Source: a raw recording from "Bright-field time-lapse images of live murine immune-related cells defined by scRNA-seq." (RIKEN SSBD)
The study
The depositors filmed single live mouse cells in bright field, then isolated each with an automated cell picker and profiled it by single-cell RNA sequencing, which gave its type. One set covers three cell lines (T cell, leukemia, hematopoietic progenitor); the other covers primary peripheral blood mononuclear cells (CD4+ T, CD8+ T and B cells).

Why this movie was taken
It is one of many in the blood-cell set, pairing a cell's live images with its sequenced type; it was not chosen for any event. It shows one primary CD4+ T cell. Greyscale transmitted light, one focal plane, Nikon Ti2-E, 20x objective; no fluorescent marker, so brightness is optical contrast and depends on focus. 30 frames, 1 min apart, 0 to 29 min. The field is 32 x 32 µm, enlarged 4x (0.08 µm per pixel as shown), with fixed contrast and no frames dropped or averaged. The crop appears to be re-centred on the cell in each frame (inferred), so travel across the dish cannot be read. No treatment, stimulus or control is recorded; medium, temperature and substrate are unknown.

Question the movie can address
What do the outline, size and internal texture of a single live CD4+ T cell look like over 29 min, and do they change?

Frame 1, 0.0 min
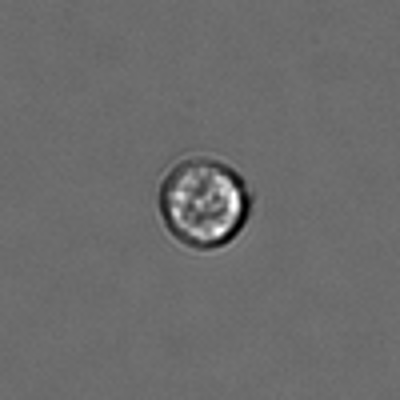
This primary mouse CD4+ T cell, its identity taken from later sequencing, appears to be resting: it is nearly circular and about 7 µm across, close to the size of an unactivated lymphocyte, whereas activated T cells typically enlarge over a day or so. In such cells a nucleus packed with condensed chromatin fills most of the volume, leaving a thin cytoplasmic shell with a few mitochondria and other organelles. The coarse mottling inside probably comes mostly from chromatin clumps and overlying organelles, but bright field cannot assign individual grains, and their contrast depends on focus.

Beneath the membrane, cortical actin tied to it by ERM proteins, together with myosin tension, normally keeps a circulating T cell round and studded with microvilli. Chemokine or antigen-receptor signals can loosen that cortex locally, letting the cell polarize with a leading edge and a uropod. Here there is no such front or tail. The only break in the outline is a small notch and nub on one side, which could be a membrane protrusion, a small bleb or an adhering particle. The smooth, sharp border suggests an intact cell. With no recorded stimulus, the series tests whether this round state holds or the cortex remodels over 29 minutes.

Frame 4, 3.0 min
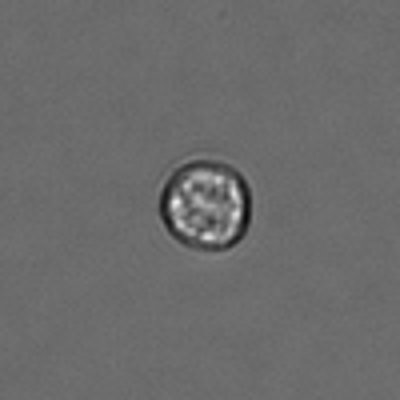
The T cell does not hold a perfectly round shape: its border flattens into shallow facets and blunt corners that shift from minute to minute, angular at 1 and 2 min and rounder again by 3 min. The mean diameter stays near 7.5 µm, so the projected area is about constant, and no facet grows into a leading edge or uropod. Small, short-lived fluctuations in cortical actin and myosin tension could produce such facets. A loosely attached, slightly uneven cell that rolls would also show a changing outline.

The surface is least tidy at 1 min, when about 2 µm of border on the flank away from the first nub is thin and beaded; it is continuous again at 3 min. The nub itself is no longer distinct, which fits a retracted protrusion, a detached particle or one turned out of view.

The internal mottling is rearranged at every minute. Chromatin clumps in interphase nuclei usually shift only a fraction of a micrometre over minutes, so wholesale chromatin remodelling is unlikely. Rotation of the cell or its nucleus, organelle movement, or a small focus change is more probable.

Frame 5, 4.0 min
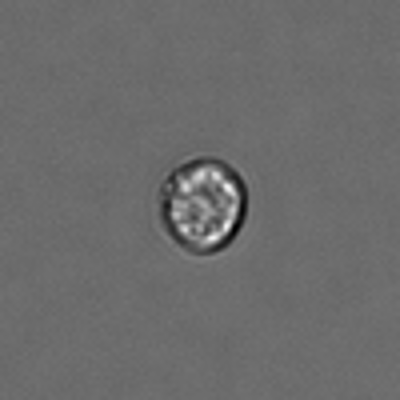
The T cell deforms slightly rather than growing. It goes from nearly round to a mild oval, about 7 by 7.8 µm, while its projected area stays about the same. A brief imbalance in cortical tension could do this, as could an uneven cell tipping to show a different profile. The interior keeps a little of its 3 min pattern, which weakly opposes a large turn, though focus can also alter or preserve texture.

A nub just under 1 µm across now sits on the flank, where the dark border is thinned and interrupted. It may be a small bleb: in other cells, cytoplasmic pressure inflates membrane that has come loose from the cortex for about 10-30 s, and a new actin cortex is then drawn back over 1-2 min (PMC4632591), so a bleb would show in only one or two frames here. A short protrusion, or a particle rotating into view, would look the same.

The nub lies nearly opposite the one at 0 min, so it need not be the same structure; it would take a large turn of the cell to carry the first one there. One small nub on a slight oval is not polarization; the cell still lacks a leading edge or uropod.

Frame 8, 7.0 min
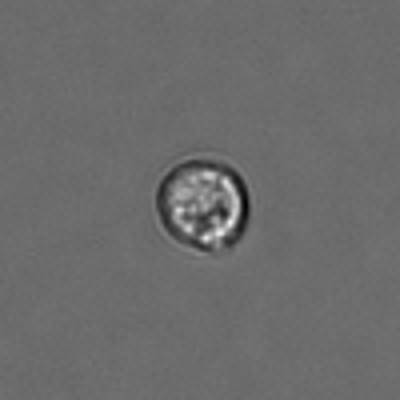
The T cell's surface is uneven again, but only locally: it rounds up with a continuous border at 5 min, becomes blunt-cornered at 6 min, and by 7 min has a roughly 1 µm gap in the border beside a blunt corner. The return to round within a minute fits an elastic, tension-bearing cortex, though a tipping cell could look the same. The gap lies nearly opposite the 4 min nub. It may be a new small bleb or thin protrusion where membrane and cortex have separated, or the same persistent feature carried around by rotation. It need not be a ruptured membrane, since the cell neither swells nor loses its internal contrast.

The interior now looks lopsided, with coarse dark patches toward the gap and finer texture opposite. Rotation could expose an off-centre nucleus and the organelles beside it; early polarization is possible, but one frame cannot establish it.

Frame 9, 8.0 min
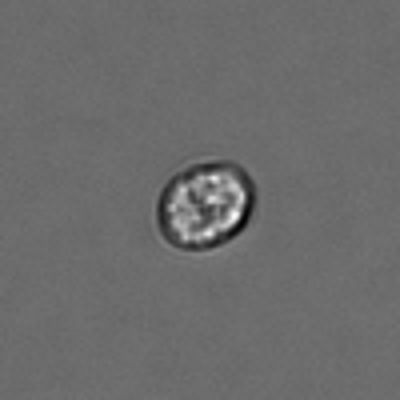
The T cell closes the border gap and stretches within one minute into the strongest oval so far. It is now about 8.4 by 6.8 µm, some 25% longer than wide, with flatter flanks, a continuous border and a projected area within a few per cent of the rounder 7 min profile. Closure fits a small bleb or protrusion being drawn back as actin and myosin rebuild the cortex beneath it, but the feature could also have rotated out of view.

The 4 min oval, which had rounded up again by 5 min, was milder, about 10% longer than wide. A rigid elongated cell tipped on end should look round but smaller. The similar areas therefore lean toward real deformation under uneven cortical tension, though a flattened, unequal-sided cell that tips is not excluded.

The dark patches now lie more centrally, so the 7 min lopsidedness was not a lasting axis, which weakens the idea of early polarization. Both ends of the oval are blunt, with no leading edge or uropod.

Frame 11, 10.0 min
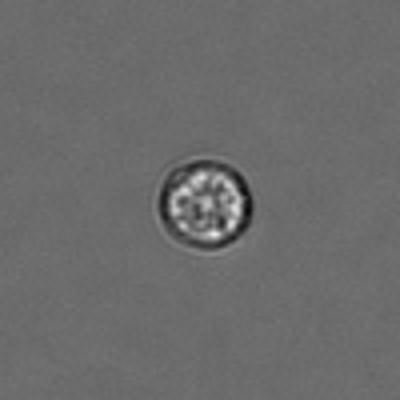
The T cell recovers from its stretch: the 8 min oval shortens by 9 min and is almost circular, about 7.4 µm across, at 10 min, with nearly the same projected area. This second return from oval to round fits a cortex in which actin and myosin tension evens out again after a local imbalance, although tipping could contribute.

Recovery is not perfectly smooth. At 9 min one flank is slightly flattened, with a bright spot against a thinned border. At 10 min a small pale pocket lies within the border on a different side. These could be brief membrane-cortex separations, small vesicles or surface folds; single frames cannot tell them apart.

The interior now shows discrete dark patches, mostly around a paler centre. Some may be chromocentres, the clustered pericentromeric heterochromatin typical of mouse nuclei, but overlying organelles or a focus change could produce the same pattern. The cell still shows no front or uropod.

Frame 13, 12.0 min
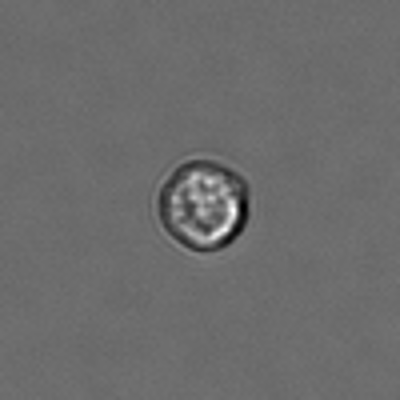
The T cell leaves its round state again over two minutes: it tapers slightly toward one pole at 11 min, then forms several blunt corners by 12 min, with its projected area about unchanged. Uneven cortical actin and myosin tension could flatten the surface between the corners. A small nick in the border holds its place from 10 to 11 min, and close to it a shoulder bulges at 12 min with a thinned border and a grainy pocket inside. This may be a weak patch of cortex where membrane is lifting, though a fold would look similar.

A central pale spot and a dark patch near the tapered pole also persist from 11 to 12 min, so large rotation is less likely in this step and real deformation more so. Beside them a pale crescent strengthens against a darker border. It lies on the flank that has carried the palest rim since the start while the texture inside has changed, so light bending at the edge explains it better than organelle-poor cytoplasm. The asymmetry is not yet polarity, as no leading edge or uropod has formed.

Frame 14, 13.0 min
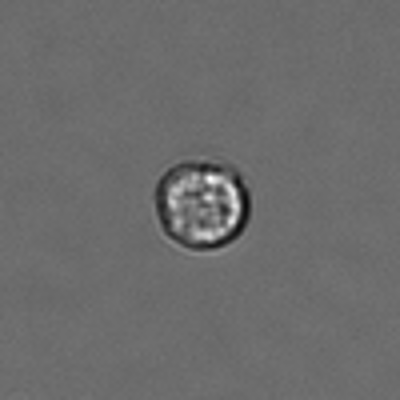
The T cell exchanges its corners for a flattened side rather than rounding up. The bulge at the shoulder and the corner at the tapered pole have softened, but the surface next to the shoulder is now nearly straight, leaving a mild oval about 7.8 by 7.1 µm, longer than wide by about a tenth, with similar projected area. Cortical actin and myosin tension has probably shifted around the cell instead of evening out, although tilting could give the same change.

The shoulder is where the cortex looks weakest. Its dark border is broken over about 1.3 µm, with a sharp step where the flat side begins. Having bulged at 12 min and broken by 13 min, this patch is more likely a slowly repairing area of cortex or a membrane fold than a bleb lasting one minute, though focus also alters border contrast.

The dark patches inside have rearranged and cannot be matched to 12 min, so rotation is not excluded. The pale crescent is patchier but keeps to its flank, which again points to light bending at the edge. No front or uropod has formed.

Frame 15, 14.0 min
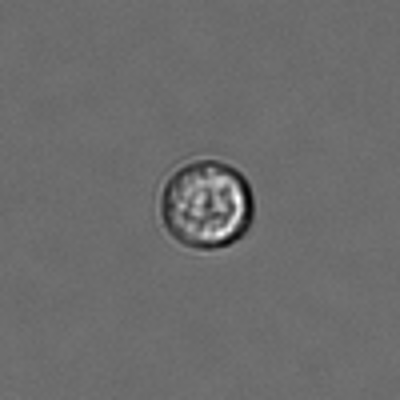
The T cell rounds up: the flat-sided oval of 13 min becomes almost circular, about 7.3 µm across, with little change in projected area. The irregular shoulder is gone, and a continuous dark border now runs smoothly across it. This fits actin re-forming beneath lifted membrane and myosin evening out the tension, about two minutes after the shoulder bulged. A passive fold smoothing out, or rotation carrying the spot out of view, would look similar.

Rotation remains a real possibility because the interior does not match the previous minute. A narrow dark bar now sits near the centre between paler areas, with an arc of small dark patches beside it. Chromatin is unlikely to reorganize that much in a minute, so turning of the cell or nucleus, organelle movement or a focus shift is more probable.

The pale crescent is again strong and stays along the same flank as at 13 min, beside the darkest border, while the texture changes. That favours light bending at the edge over organelle-poor cytoplasm. The cell shows no front or uropod.

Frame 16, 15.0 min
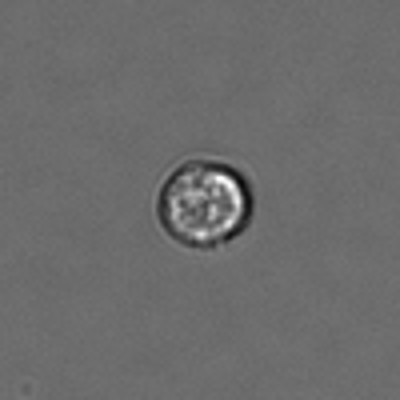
The T cell leaves its round state within a minute, so the recovery at 14 min was a pause rather than a stable endpoint. It is now a mild oval, about 7.6 by 7.1 µm with similar projected area, and has a flattened shoulder and a blunt corner. Small, uneven changes in cortical actin and myosin tension could do this, though a slight tilt would look similar.

Just beyond one end of the pale crescent, the border turns ragged and has a narrow nick, well under 1 µm wide. It may be a surface fold or a small patch where membrane is loosening from the cortex; no bleb has clearly inflated there.

The central bar has gone, and dark patches now form a mottled area surrounded by a paler rim. This could be the nucleus within thin cytoplasm, but the strongest part of the rim still follows the same flank, so edge optics probably contribute. No front or uropod has formed.

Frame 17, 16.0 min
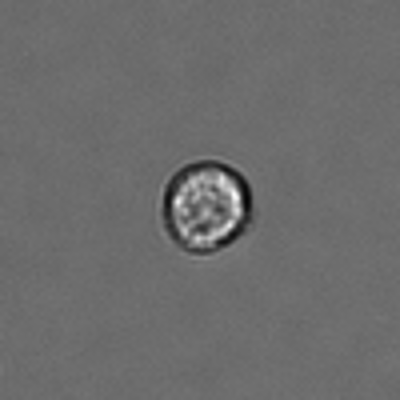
The T cell keeps shifting its shape rather than settling into a circle. It is still slightly oval, about 7.6 by 7.2 µm with similar projected area, but its long axis has swung about 50° from the 15 min one. Cortical actin and myosin tension may have relaxed along one axis and tightened along another, or the cell may have turned as a whole.

The surface gives mixed evidence. The flattened shoulder and the ragged nick have both smoothed, which fits local cortical repair. A small step with a faint, blurred edge now interrupts the border at a blunt corner farther round the same side. It could be a new fold or tiny protrusion, or the nick carried there by rotation: it lies about as far round, and in the same direction, as the long axis has swung.

Inside, the patches have rearranged, with a distinct dark one near one end, and cannot be matched even allowing for such a turn, so rotation is unproven. The pale rim is now more even around the cell, though still strong on its usual flank. The cell has formed no front or uropod.

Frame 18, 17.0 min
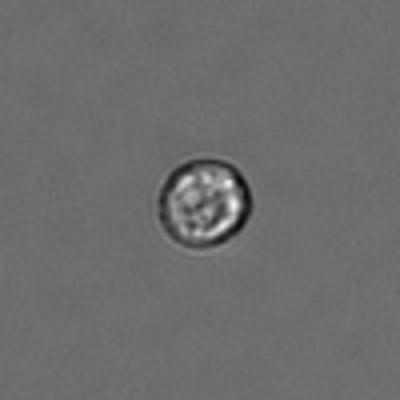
The T cell smooths its outline without rounding up. It is still slightly oval, about 7.6 by 7.2 µm with similar projected area, and its long axis has swung back only about 30°, part of the way toward its 15 min direction. Cortical actin and myosin tension is probably fluctuating around the cell rather than building along a stable axis, although tilting could contribute to so small a difference.

The step at the blunt corner has smoothed into a continuous dark border, leaving only a gentle angle. A small fold or protrusion pulled back within the minute would fit, as would rotation out of view.

Inside, a rounded pale area about 1 µm across now stands out beside dark patches and bands. It could be a vesicle or a less condensed part of the nucleus, but the broader, smoother texture suggests that a focus change also contributes. The pale rim breaks into segments yet stays strongest on its usual flank, again favouring edge optics. No front or uropod has formed.

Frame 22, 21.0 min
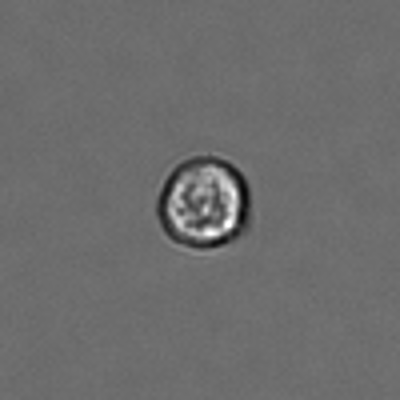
The T cell goes through another bout of surface deformation and recovery. At 18 min it is an oval about 7.7 by 7.1 µm, with a narrow border gap on one shoulder and shallow dents that set off a blunt cap at one end. By 19 min the gap and dents are gone, leaving that end tapered with a faint border. At 20 min the border there breaks into fragments over roughly 3 µm, while the long axis swings roughly across the 18 min one.

Weakened cortex where membrane lifts or folds would explain this faint-then-broken sequence, although rotation could bring in a new feature. By 21 min the cell is rounder, about 7.4 µm across, and the broken stretch is continuous again; a slight step with a faint haze outside it now lies about a quarter-turn away. Its similar projected area and preserved contrast argue against rupture; actin and myosin probably restored the cortex.

A three-armed dark pattern around a pale spot at 20 min is blurred into new shapes a minute later, but the pale spot and the dark areas beside it partly keep their places. Focus, a small turn or organelle movement is therefore likelier than chromatin remodelling or a large roll. There is still no lasting front or uropod.

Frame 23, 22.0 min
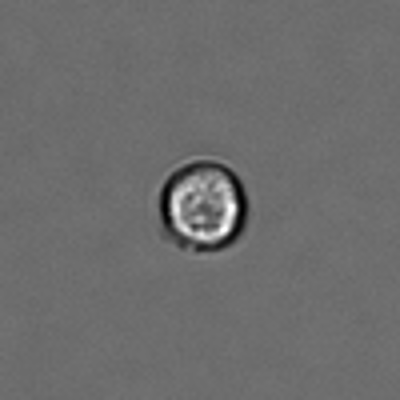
The T cell's surface loosens again while its body stays nearly round, about 7.3 µm across. Over roughly 2 µm of one shoulder the border has thinned, with a gap of about 0.5 µm beside a small nub and a faint grey haze just outside. Membrane lifting from weakened cortical actin, as a small bleb or fold, would explain this, but so would a short protrusion or an adhering particle. The profile is slightly smaller than at 21 min, by too little to separate from focus, so the cell is not visibly swelling.

The gap lies where the border was broken at 20 min and whole at 21 min, so one patch of cortex may be failing repeatedly. The step and haze seen at 21 min lay about a quarter-turn away, and one feature could instead have been carried round. However, a dark band with a pale spot beside it stays near the same end, weakly arguing against so large a turn of the whole cell. The pale rim now runs strongly along both flanks, which probably reflects edge optics or focus. The cell still has no front or uropod.

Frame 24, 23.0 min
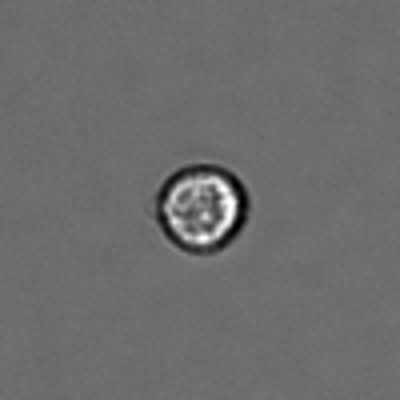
The T cell draws its loosened surface back in and becomes almost circular, about 7.4 µm across, within a minute. A continuous dark border replaces the thinned, broken shoulder. Cortical actin re-forming under lifted membrane, with myosin evening out the tension, would explain this repair. The profile is slightly larger than at 22 min but close to its 21 min size, so it gives no evidence of swelling.

The surface is not entirely smooth. A very faint arc lies just outside the border, farther round the same side from the old gap, and a slight step sits on the opposite flank. The arc could be a thin protrusion or membrane fold out of focus, or the 22 min nub carried there by rotation.

Inside, the pale spot stays near the centre, but the dark band beyond it now appears as separate patches. This partial match argues weakly against a large turn; a smaller turn, organelle movement or focus could account for the rest. No front or uropod has formed.

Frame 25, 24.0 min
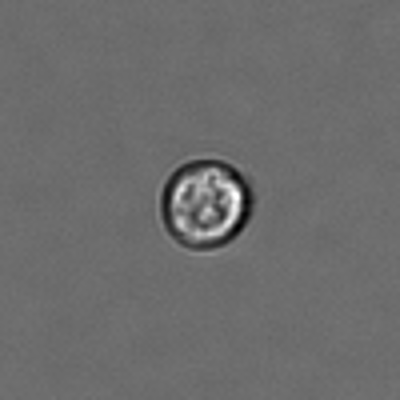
The T cell stays close to round for a second minute, about 7.4 µm across with similar projected area, while its surface remains uneven in small places. The faint arc outside one flank has gone, as expected if a thin protrusion or fold was pulled back, though focus or rotation could also hide it. On the opposite flank, near the slight step seen at 23 min, the border now comes to a blunt corner with a tiny dark point. Cortical actin may be pushing out a short protrusion or holding a membrane fold there, but an adhering particle would look similar.

The interior matches the previous minute better than in most steps: the pale central spot, now broader, and a dark patch near one shoulder keep roughly their places. This argues against a large turn of the cell. A small dark spot ringed by a pale loop now sits near the border; it could be a vesicle or other organelle, but the brighter outer halo and softer rim suggest a focus shift contributes. No front or uropod has formed.

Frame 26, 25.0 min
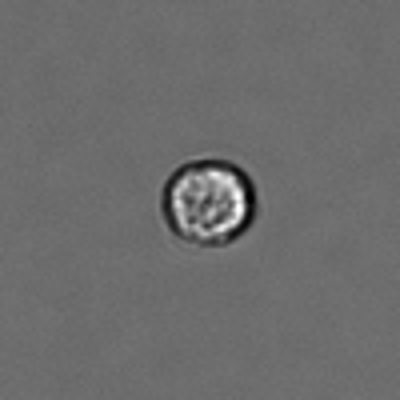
The T cell's cortex loosens again after two nearly round minutes. The cell shortens along one axis into a very mild oval, about 7.5 by 7.0 µm with similar projected area. At one end of that shorter axis, where the border was smooth and continuous at 24 min, it is now flattened, faint and grainy over roughly 3 µm, with a small pale pocket inside it. Membrane lifting or folding over weakened cortical actin would explain this, but no distinct bleb has formed.

The blunt corner and its dark point, about a quarter-turn away, have smoothed, as if a short protrusion or fold was drawn in. Rotation could have carried that corner to the new patch, but the pale spot near the centre and the dark patch just beyond it keep roughly their places, weakly opposing so large a turn. The small ringed spot near the border has vanished, so it was probably a moving organelle or a focus effect. No front or uropod has formed.

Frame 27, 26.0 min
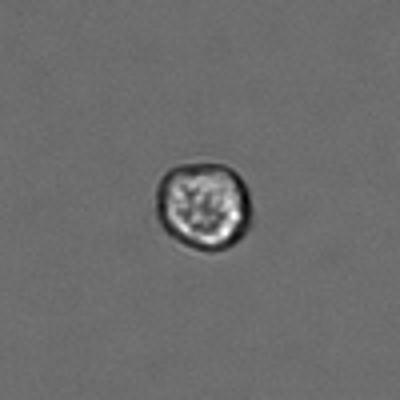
The T cell repairs one side of its surface while the opposite side flattens. The faint, grainy patch of 25 min now has a continuous dark border that curves outward into a blunt end, as expected if cortical actin re-formed beneath loosened membrane within the minute. Across the cell, a side that was smoothly curved is now nearly straight over about 3 µm and very slightly dented, and one flank beside the blunt end has also straightened. The outline is about 7.9 by 7.1 µm, more distorted than in the preceding minutes, with projected area changed by only a few per cent, so uneven cortical tension has probably redistributed the shape rather than changed the cell's size.

A half-turn could have carried the flattened patch across, and the dark patches inside match 25 min too poorly to rule that out. The pale rim is now strongest around the blunt end and weak beside the flat side. This follows the new edge shape and again suggests edge optics, though a tilt could contribute. The blunt end is not a leading edge, and no uropod has formed.

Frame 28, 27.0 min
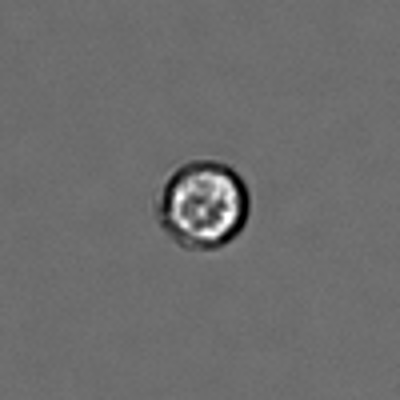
The T cell rounds up over most of its surface while its membrane appears to lift along one flank. The side that was flat and dented at 26 min now curves smoothly, as expected if cortical tension evened out there. The neighbouring flank, which had straightened at 26 min, now has a small border gap and, over roughly 3 µm, a low, faint-edged fringe with a pale pocket about 1 µm across. This is the clearest bleb-like feature so far: membrane may have separated from weakened cortical actin, and cytoplasmic pressure could be pushing it outward. A ruffle, fold or adhering debris would look similar.

The main body is about 7.0 µm across, slightly smaller than before, but its thicker border and stronger contrast suggest a focus change, so shrinkage is not established. The pale central spot, now sharper, and its surrounding dark patches only partly match 26 min, so some rotation remains possible. No leading edge or uropod has formed.

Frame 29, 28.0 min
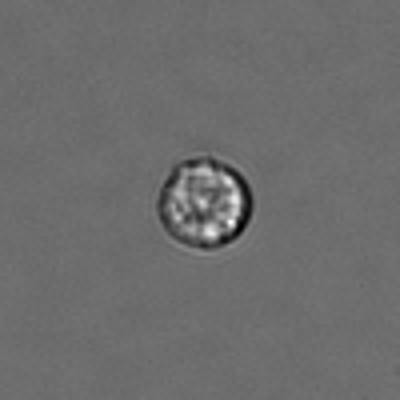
The T cell smooths the flank where its membrane seemed to lift at 27 min. The fringe, its pale pocket and the border gap have given way to an even curve, though the border there is still thinner and greyer than on the opposite side. Cortical actin may have re-formed beneath a small bleb and drawn it in, or the bleb may have merged into the rounded outline; its loss within a minute makes firmly stuck debris less likely.

The surface loosens elsewhere: one shoulder is flattened and slightly stepped, and a tiny nub sits over a notch in the border beside it. This could be a new protrusion or fold, or the old feature carried round. A pale spot remains at the centre, but a central spot stays put when a cell spins in the image plane, and the patches around it do not match 27 min, so a turn cannot be excluded.

The profile, about 7.5 µm across, is back near its usual size. With a thinner border and finer interior texture, this supports focus rather than shrinkage at 27 min, and does not show swelling. No front or uropod has formed.

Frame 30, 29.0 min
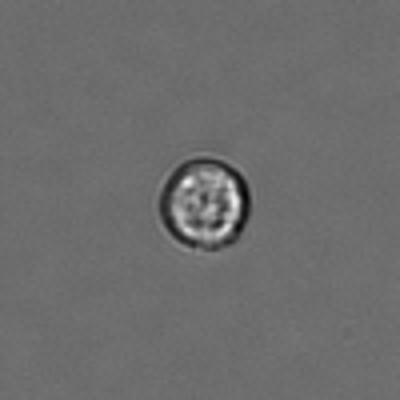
The T cell smooths one side of its surface while a new irregularity appears nearly opposite. The stepped shoulder, nub and notch of 28 min give way to a thick, continuous border, as expected if cortical actin re-formed beneath loosened membrane. At the other end, a small nick and a thinned border about 2-3 µm long mark a low bulge, probably a shallow bleb or fold. A half-turn could have carried the old feature there.

The interior is rearranged, with a dark spot now near the centre, and matches 28 min no better than unrelated minutes would. It therefore cannot say whether the cell turned, and the broader border and softer texture suggest that focus contributes.

The profile remains about 7.3 by 7.5 µm. Over 29 minutes the cell kept its size and internal contrast, its mean diameter staying between about 7.2 and 7.6 µm, with repeated minute-scale surface changes but no lasting front or uropod. This fits a living, unpolarized lymphocyte with an active cortex, although rolling and focus remain partial explanations.

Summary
This CD4+ T cell behaves like a living, unpolarized lymphocyte whose surface keeps yielding slightly and recovering. In such cells, cortical actin held to the membrane by ERM proteins and tightened by myosin normally maintains a round shape. None of these molecules is labelled here, so their roles are inferred.

The cell began nearly circular, about 7.3 µm across. It became mildly oval at 4 min and most elongated at 8 min (about 8.4 by 6.8 µm), recovering by 10 min. It was blunt-cornered at 12 min, flat-sided at 13 min, oval at 15, 18, 20 and 25 min, and flattened on one side at 26 min. It was close to round at 5, 10-12, 14, 19 and 22-24 min, with similar projected area. Small gaps, nubs or thinned borders came and went, most bleb-like at 27 min. Most had changed or gone by the next frame, as expected if cortex re-formed beneath loosened membrane, though rotation or focus could mimic this. At 29 min a nick and low bulge remained. The cell formed no lasting leading edge or uropod.

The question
Partly. The outline is nearly circular to mildly oval, with repeated small changes; only at 8 min is it about 25% longer than wide, and next most at 9 and 26 min. Mean projected diameter stays at 7.2-7.6 µm with no trend; small differences, as at 27 min, accompany focus changes. One focal plane cannot establish volume.

The interior is a mottled mixture of dark and pale patches that rearranges in most minutes, beyond what any simple turn in the image plane explains. Some patterns persist (11-12 and 23-24 min) or partly return (20 and 24 min). The pale crescent and darkest border keep to one side throughout while the texture changes, so they are mostly optical. The movie cannot separate nuclear or organelle movement from rolling and focus. One cell cannot represent all CD4+ T cells: another in the set became strongly elongated and lobed, after a cell-like object overlapped it, while a B cell stayed as round as this one.

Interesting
1. Border irregularities appear on every side, but from 20 min several (20, 22, 25, 27 and 29 min) fall within about the same quarter of the outline, with intact borders between. This could be one weak patch of cortex failing repeatedly. Confidence is low, because the bias over the whole movie could be chance and the border is optically fainter there. A membrane dye with an actin reporter, imaged in 3D every few seconds, would track it.

2. The outline alternates between oval and round without settling on an axis. Fluctuating cortical tension could keep an unpolarized cell deformable. Confidence is moderate that the shape changes, but low about the mechanism. Fixed cells would control for rolling and focus; inhibiting myosin or ROCK in live cells would test contractility.

3. The internal pattern often changes within a minute, yet the dark patches flanking a pale spot at 20 min are seen again at 24 min. A stable nuclear or organelle arrangement moving in and out of focus, or tipping out of the image plane, explains this better than chromatin remodelling or a steady spin. Confidence is moderate against remodelling, low between the others. Labelling DNA, mitochondria and surface points in z-stacks would separate nuclear turning, organelle movement and whole-cell rolling.

